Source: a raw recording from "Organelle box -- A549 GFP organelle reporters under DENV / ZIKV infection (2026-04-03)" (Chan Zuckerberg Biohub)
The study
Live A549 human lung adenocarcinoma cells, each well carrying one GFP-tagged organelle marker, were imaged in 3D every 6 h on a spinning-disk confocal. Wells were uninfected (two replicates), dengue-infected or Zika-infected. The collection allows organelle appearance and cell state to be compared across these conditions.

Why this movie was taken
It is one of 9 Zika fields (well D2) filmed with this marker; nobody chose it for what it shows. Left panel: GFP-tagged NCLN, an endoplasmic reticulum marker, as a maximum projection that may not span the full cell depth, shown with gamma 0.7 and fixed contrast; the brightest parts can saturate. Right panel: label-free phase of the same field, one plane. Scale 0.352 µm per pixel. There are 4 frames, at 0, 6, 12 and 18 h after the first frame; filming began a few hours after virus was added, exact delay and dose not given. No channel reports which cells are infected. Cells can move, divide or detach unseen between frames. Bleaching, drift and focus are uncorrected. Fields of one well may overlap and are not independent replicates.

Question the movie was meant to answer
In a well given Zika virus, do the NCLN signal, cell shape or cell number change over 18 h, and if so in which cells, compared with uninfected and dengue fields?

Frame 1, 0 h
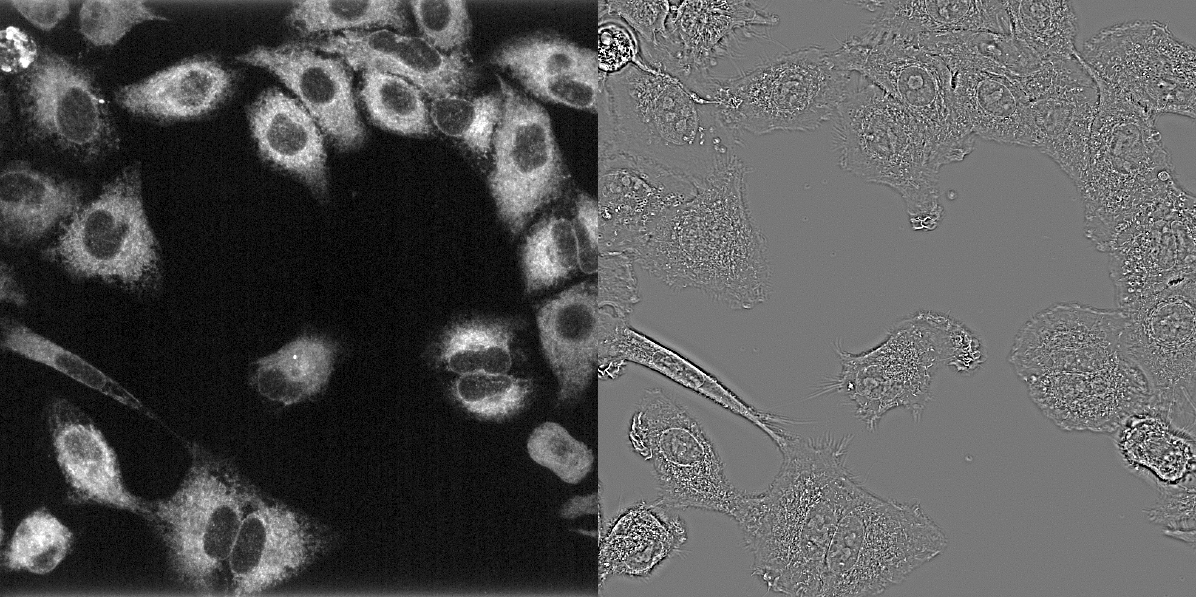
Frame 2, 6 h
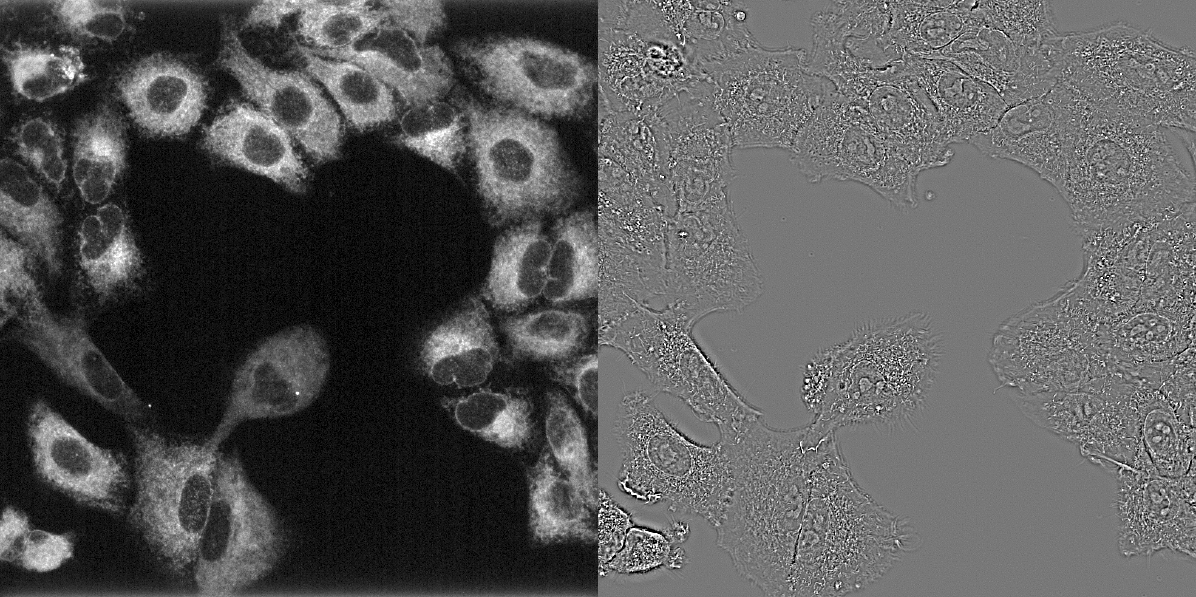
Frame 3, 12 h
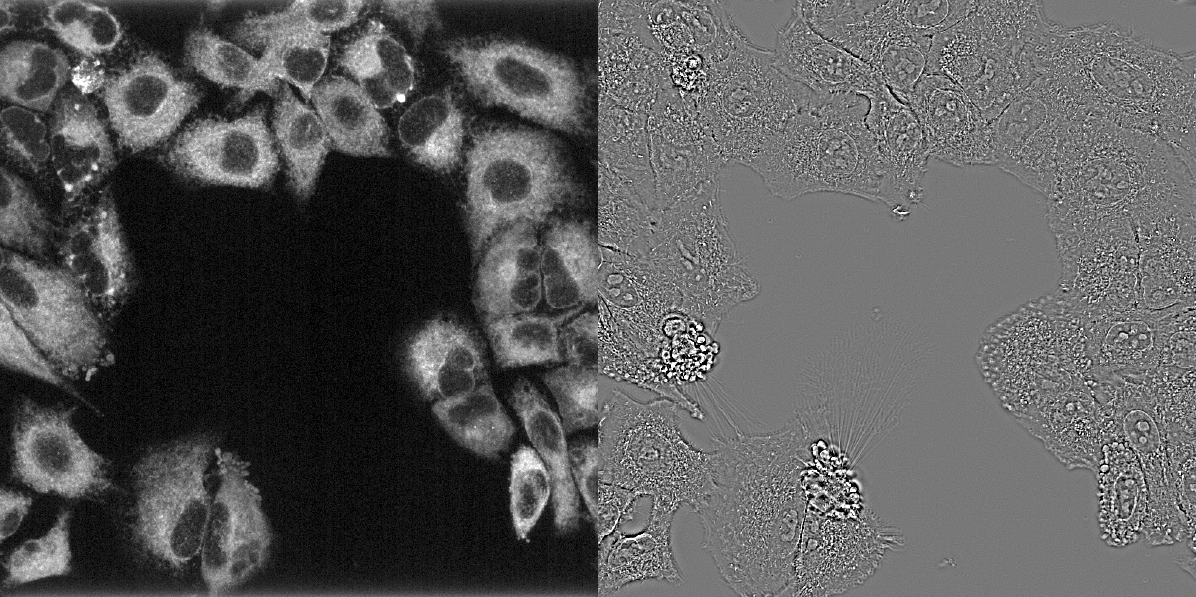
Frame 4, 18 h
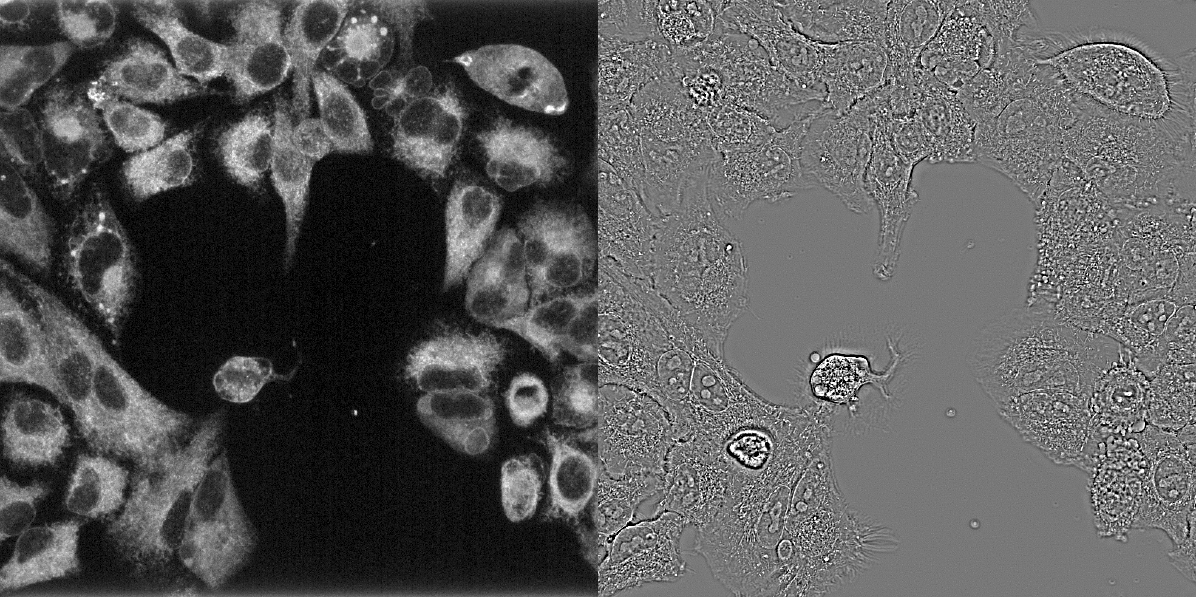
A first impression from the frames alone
Ordered ER remodelling in attached cells: cap, then puncta, then compact mass with a thinned peripheral ER. Frames: both cells have a dense one-sided NCLN cap at 6 h, bright puncta at 12 h, and a compact, even-textured mass in the nuclear concavity at 18 h. At 18 h the lower cell keeps a clear NCLN nuclear rim, while its cytoplasm outside the mass and puncta looks dimmer than in neighbours. This suggests NCLN has been redistributed into three pools (mass, puncta, envelope) rather than uniformly increased. Established: flaviviruses gather ER membrane beside the nucleus. Inference: this is a developing Zika compartment that draws in peripheral ER. ER stress, ER-phagy or aggregation of the GFP-tagged marker could do the same, and 6 h gaps limit identity.

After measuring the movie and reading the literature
ER clump beside the nucleus in Zika-well cells
In a well given Zika virus, two touching cells (infection not tested) show a dense cap of an ER protein beside the nucleus, then bright dots, then a sharper clump in a dent of the nucleus; this resembles the ER-rich compartment already filmed in Zika-infected cells, but the clump gains no protein after the cap stage.

No test of infection, viral replication or puncta identity is possible on this record, and all Zika fields come from one well. What follows is about form.

Two touching cells on the left island show what the first reader described: a one-sided NCLN cap at 6 h, bright round spots at 12 h, and an even mass in the hollow of the nucleus at 18 h with spots remaining (2 of 2 cells). The nuclear rim is clear in one of them. A strict spot filter gives 0, 2, 10 and 10 spots over time in this field, about half in the pair. Whether these are the same cells as at 0 h is not secure.

The claim that the mass progressively draws in peripheral ER came out against. With display gamma undone, core brightness and core-to-outside ratio are highest at 6 h; total signal is steady within about 15%; the brightest 22% of the cell holds 45-49% throughout; the share in the mass shows no lasting rise. Signal outside falls 12-18%, unevenly, and texture evens out clearly in one cell only. Thus ER is already concentrated at 6 h and then changes shape. Same-field neighbours hold 30-37% in their brightest 22%, but one of seven uninfected regions reached 47%. A maximum projection that may miss depth could produce part of the cap, the mass brightness and its changes; it explains discrete spots less well.

Mass with puncta also occurs at two sites in one of two other Zika fields; the second has only mass-like caps. I saw it in neither of two uninfected fields and not in the one dengue field, where smooth masses occur and two filter spots were not inspected. The cap is not diagnostic: a right-hand pair with caps at 0-6 h lacks a mass at 18 h. My automated mass score failed to separate conditions.

The likeliest reading (about 0.65) is a known structure. Live imaging in Zika-infected HeLa cells shows sparse ER, small clusters and a perinuclear mass of 50-300 µm²; masses here are 44-106 µm². The published 50.9% share is not directly comparable, since the mass here holds 20-34%. Fixed U87 cells show a similar crescent with dsRNA, and JEV concentrates ER in A549 cells. What is left is the NCLN marker and an apparent order, cap before lasting puncta, against the published merging of scattered clusters. Six-hour gaps could hide such merging. ER-phagy, ER stress or marker aggregation may make the spots.

The deciding test is imaging every 10-20 min in full 3D, then staining the same cells for dsRNA, NS3, LC3 and a second ER marker.

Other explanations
1. Ordinary polarity or a recently divided pair: about 0.4 for the 6 h cap alone, 0.1 for the whole sequence. For: the two cells mirror each other; caps occur in uninfected cells; a right-hand pair (2 cells, identity unverified) has caps at 0-6 h and no compact mass at 18 h, so only 2 of the 4 capped cells followed went on to a mass. Against: the later mass with puncta was not seen in 2 uninfected fields.
2. ER stress, ER-phagy or NCLN-GFP aggregation makes the puncta: about 0.3, compatible with infection. For: bright round spots in cells without phase-dense debris. Against spontaneous aggregation: 1 strict spot in 8 uninfected frames. Not tested with LC3.
3. Cytotoxic or bystander response without replication in these cells: about 0.15. The cells stay spread and attached, which argues only against death.
4. Projection, focus or cell thickness: about 0.15 as full cause of cap and mass brightness. A maximum projection over partial depth makes thick regions and nuclear dents look bright, and can change core level, texture and edge between frames. It is less able to make discrete puncta in certain cells. Field median 0.103, 0.127, 0.148, 0.139 argues against overall bleaching.

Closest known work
NEAREST: PMC10754076 (opened): live imaging of an ER reporter in Zika-infected HeLa cells; sparse ER, small clusters, one perinuclear mass of 50-300 µm² with dsRNA and viral proteins; dengue too. Same: mass, clusters, sparse surroundings. Different: there clusters arise at many sites, merge and mostly vanish; here a cap is seen before puncta, which remain at 18 h. Left as new: NCLN as marker, A549 with Zika in live cells, and a possible difference in order seen in two cells.
PMC7708840 (opened): Zika in U87 cells, dense ER crescent overlapping dsRNA; fixed, no sequence.
PMC11915877 (opened): JEV concentrates ER beside the nucleus, including in A549; different virus.
PMC9640912 (opened in part): perinuclear ER signal rises in live dengue-infected cells; here it does not rise.
PMC13517270 (opened in part): Zika compartment by the nucleus and an NS3-driven likeness; fixed.
PMC10698153 (word search only): Zika-remodelled ER proteome; NCLN not found in the main text, tables not seen.
PMC8435300 (abstract only): tomography of Zika factories.

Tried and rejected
A loose spot count picked up ER texture in all conditions. An automated compact-mass detector found hits in every movie, uninfected included, and did not separate conditions: this counts against specificity of the mass, which therefore rests on unblinded reading by eye of mass with puncta. No statistics were attempted: two cells, one well. Reference circles were rough and sometimes included nuclei or overlapping cells. No repeated frames seen.

